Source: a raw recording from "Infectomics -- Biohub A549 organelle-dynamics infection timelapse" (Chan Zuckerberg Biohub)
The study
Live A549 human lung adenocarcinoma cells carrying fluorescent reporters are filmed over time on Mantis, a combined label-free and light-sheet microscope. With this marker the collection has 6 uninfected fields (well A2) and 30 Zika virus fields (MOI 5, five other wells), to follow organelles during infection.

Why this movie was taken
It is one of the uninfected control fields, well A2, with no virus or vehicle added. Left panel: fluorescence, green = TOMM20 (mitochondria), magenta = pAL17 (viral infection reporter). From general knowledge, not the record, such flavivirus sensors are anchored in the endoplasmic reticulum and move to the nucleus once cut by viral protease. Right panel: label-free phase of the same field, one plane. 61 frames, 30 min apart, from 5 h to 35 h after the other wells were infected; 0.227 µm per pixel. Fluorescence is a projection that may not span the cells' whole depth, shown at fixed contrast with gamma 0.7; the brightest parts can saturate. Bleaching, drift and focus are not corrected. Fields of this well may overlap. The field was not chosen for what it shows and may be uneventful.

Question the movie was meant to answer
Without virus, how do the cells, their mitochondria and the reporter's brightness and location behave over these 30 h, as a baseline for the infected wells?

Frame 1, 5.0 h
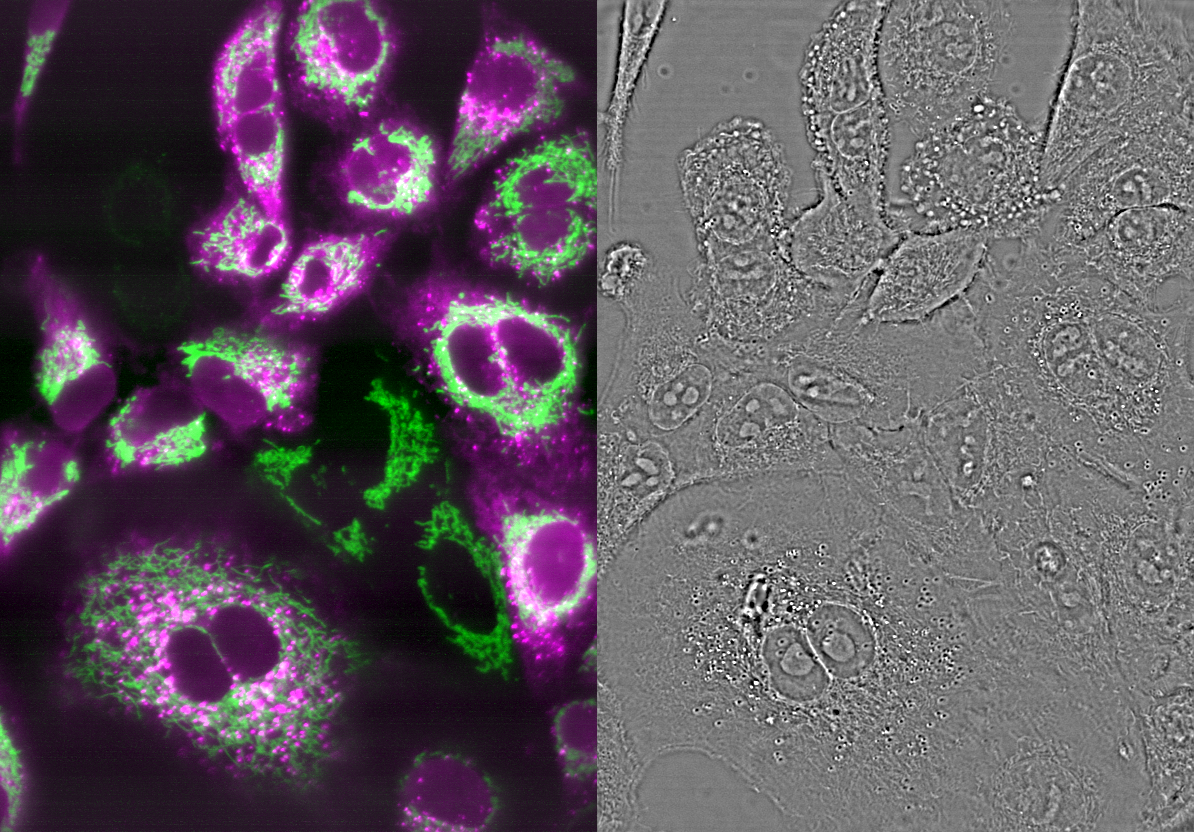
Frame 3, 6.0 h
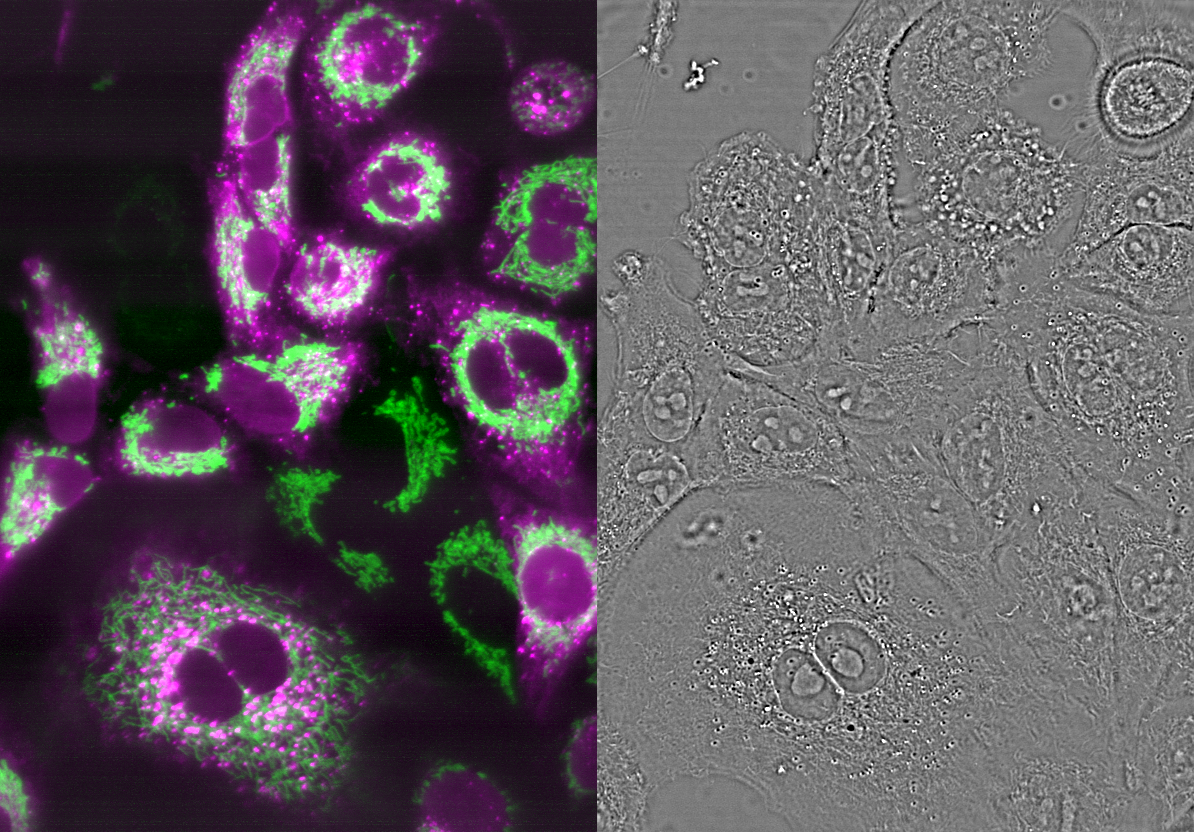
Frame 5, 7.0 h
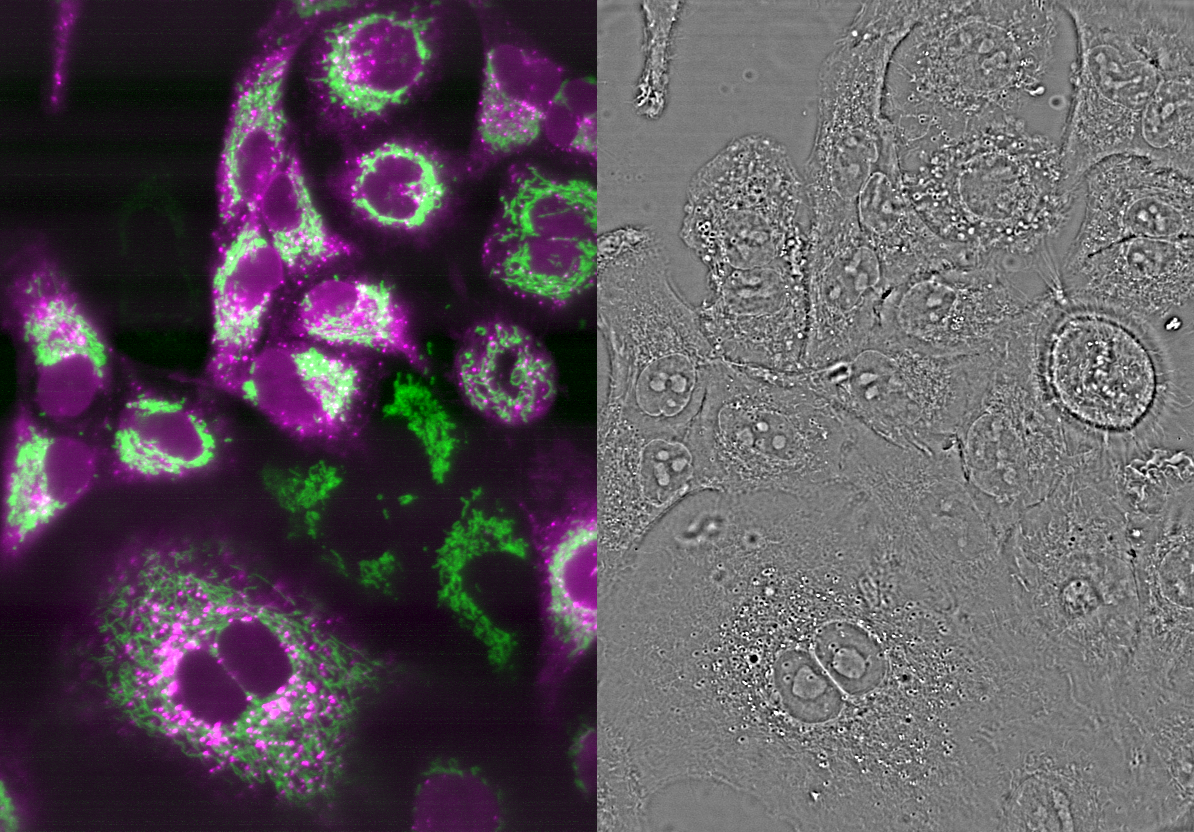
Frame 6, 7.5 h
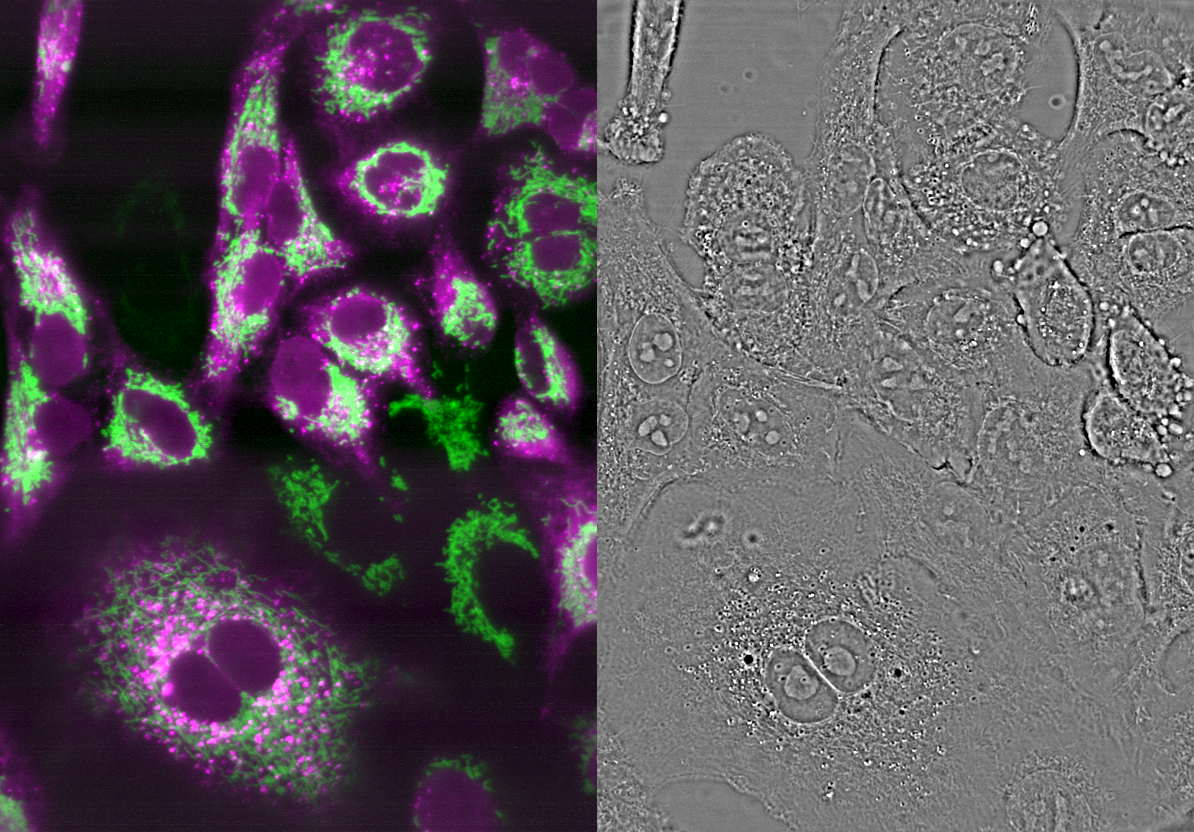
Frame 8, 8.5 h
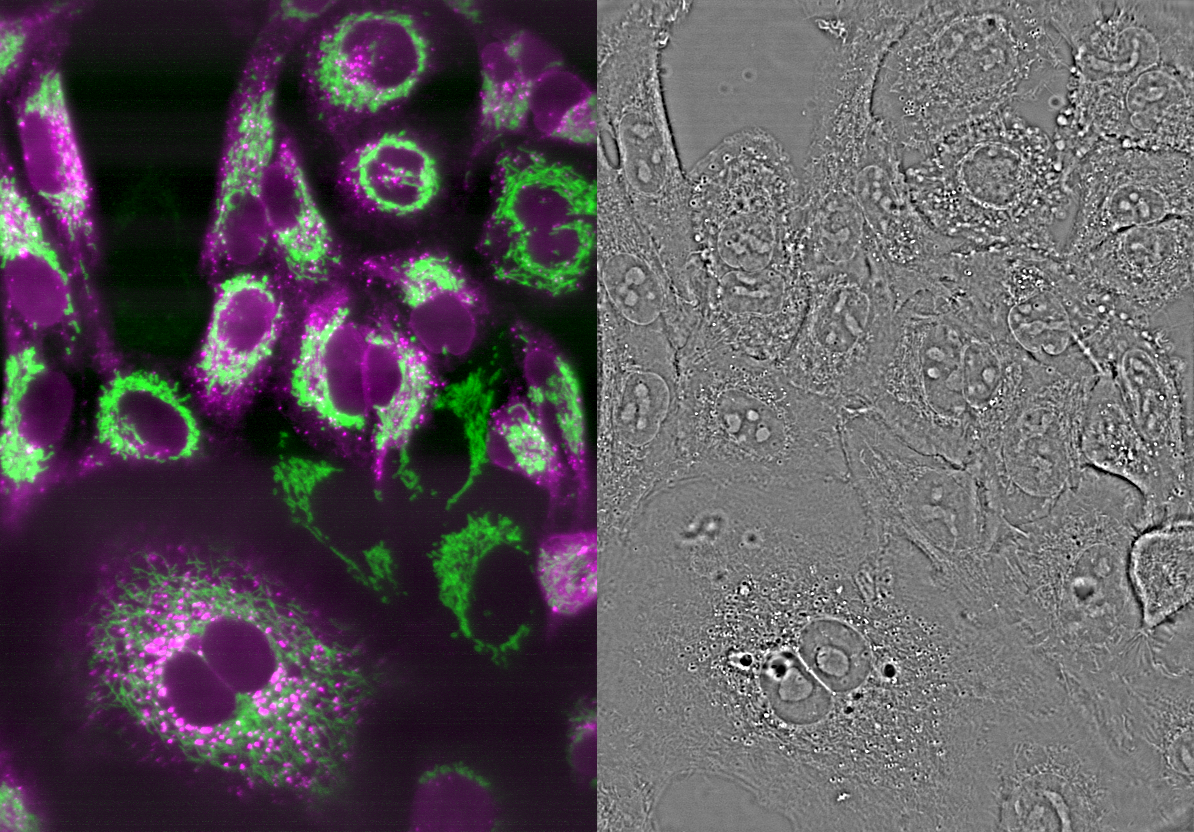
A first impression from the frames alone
Apparent three-way division of a binucleate cell. Seen: two nuclear outlines blur together, the cell rounds with one TOMM20-poor centre at 7.0 h, and three separate bodies each containing mitochondria are present at 7.5 h; they flatten at different speeds. Established: extra centrosomes in tetraploid cells can form multipolar spindles and aneuploid daughters. A tripolar spindle is inferred. Three surviving products from one mitosis in an unperturbed control would matter for A549 heterogeneity, and mitochondria are partitioned among all three.

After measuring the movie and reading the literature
One two-nucleus cell divides into three cells
In an untreated culture, a single lung cancer cell with two nuclei rounded up once and split into three separate cells, each with mitochondria and one nucleus, and none was seen to die or fuse again over about the next 27 hours.

What cannot be tested comes first. There is no DNA, centrosome or membrane label and frames are 30 min apart, so spindle poles, tetraploidy and aneuploidy are not shown. What is shown is one event (1 mother, 3 products).

At 5-6 h an A549 cell near the right side of the field holds two nuclei separated by a narrow cleft lined with mitochondria. At 6.5 h the nuclear outlines disappear inside a single retracting outline, and at 7.0 h there is one large round mitotic cell. Half an hour later there are three bodies, all with mitochondria, two touching and one apart. They flatten, and a thin bridge runs from the upper daughter to the junction of the other two. Each has one nucleus by 12.5 h.

The main objection was a hidden third cell. An overlapping field shows the same event with its surroundings; the neighbours there differ from the mother in marker levels, and no matching extra cell is present. Two cells dividing side by side look different: in field A_2_0002 two round cells yield four nuclei. A neighbour in the same movie gives two products.

Projection does not explain the count: the three bodies are also seen in the phase image, which is one plane, and in a second field. Projection and limited depth do affect the TOMM20 amounts, and a single plane could make a tilted plate look branched.

A tripolar spindle is likely but inferred. Dense bodies in the 7.0 h cell lie in three arms in that one frame; 2 of 4 other mitotic cells compared show one straight plate and 2 could not be scored. A second furrow soon after a bipolar division remains possible, and the contact between two products fits it.

No product was seen to re-fuse, die or divide again. Two were followed in every frame to 35 h; the third was followed in sampled frames to 34.5 h and touches a similar cell at about 16-17 h, so its later identity is likely, not certain. Each received roughly a quarter to two fifths of the TOMM20 signal, but the shares moved by up to ten points between frames and two ranks reversed.

No independent case was noticed in 0 of 4 other movies, without a count of mitoses. The biology is in print: binucleate cells filmed giving three daughters (PMC5355243), viable spontaneous tripolar mitosis at 1-2 % in an untreated line (PMC13325660), and multipolar division in toxin-treated A549 (PMC6039982). This is one more case of a known kind. For this dataset it means a three-way division in an infected well cannot, by itself, be credited to virus.

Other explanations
1. A third cell already under or beside the mother, about 3 %. Against: the overlapping field shows the surroundings at 6.0-7.0 h with no extra cell of matching TOMM20 and pAL17 level; all three bodies are rounded or blebbing at the same time. A thin cell outside the imaged depth is not strictly excluded.
2. Two adjacent mononucleate cells dividing together, about 2 %. Against: one outline at 6.5 h, one round cell at 7.0 h, three products. In A_2_0002 two adjacent divisions show two round cells and then four nuclei.
3. Bipolar division followed within 30 min by a second furrow in one half, about 10 %. For: B and C touch at 7.5 h while A lies apart, and only a bridge from A to their junction was resolved. Against: the Y-shaped pattern and a nucleus in each product.
4. Three-way cleavage with later re-fusion of two products. Not seen; A and B firmly separate to 35 h, C likely so to 34.5 h.

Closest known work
Nearest, PMC5355243 (passages opened): binucleated HBEC and MeT5A cells filmed in tripolar mitosis giving three daughters, with chromosome counts by FISH; multipolar in about 10 % (HBEC) and 57 % (MeT5A) of cytochalasin B binucleates. Same: binucleate mother, three daughters. Differs: other lines, asbestos or drug induced.
PMC13325660 (opened): spontaneous multipolar mitosis in MCF10A, about 1-2 %, mostly tripolar, 99.4 % of cells surviving. Same: spontaneous and viable. Differs: cell line, no mitochondria in the passages read.
PMC3208627 (opened): tripolar mitosis of cytochalasin-induced tetraploid cells; lung line H1299 was among those studied. Differs: induced, not A549.
PMC6039982 (opened): multipolar mitosis in filmed A549 under yessotoxin.
PMC2289843 (opened): tripolar segregation in HEK293 and tumour lines.
PMC6721694 (opened): multipolar division of polyploid cells, also in unheated controls.
Left as new: only that this is an untreated A549 cell with a mitochondrial marker. One search on mitochondrial sharing gave no match in its hits.

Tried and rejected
Total TOMM20 of mother against daughters: rejected, because signal fell nearly fourfold on rounding. Ellipse for C at 16.5 h missed the nucleus, discarded. Texture maps of the 7.0 h cell are compatible with a Y but not proof. Unequal mitochondrial inheritance: not supported, the ranking of B and C reversed between 7.5 and 8.0 h. Candidate repeats in A_2_0002 and A_2_0006 were two adjacent divisions or showed no clear third product. A last full-field sheet of the main movie was not displayed, so all mitoses were not counted.

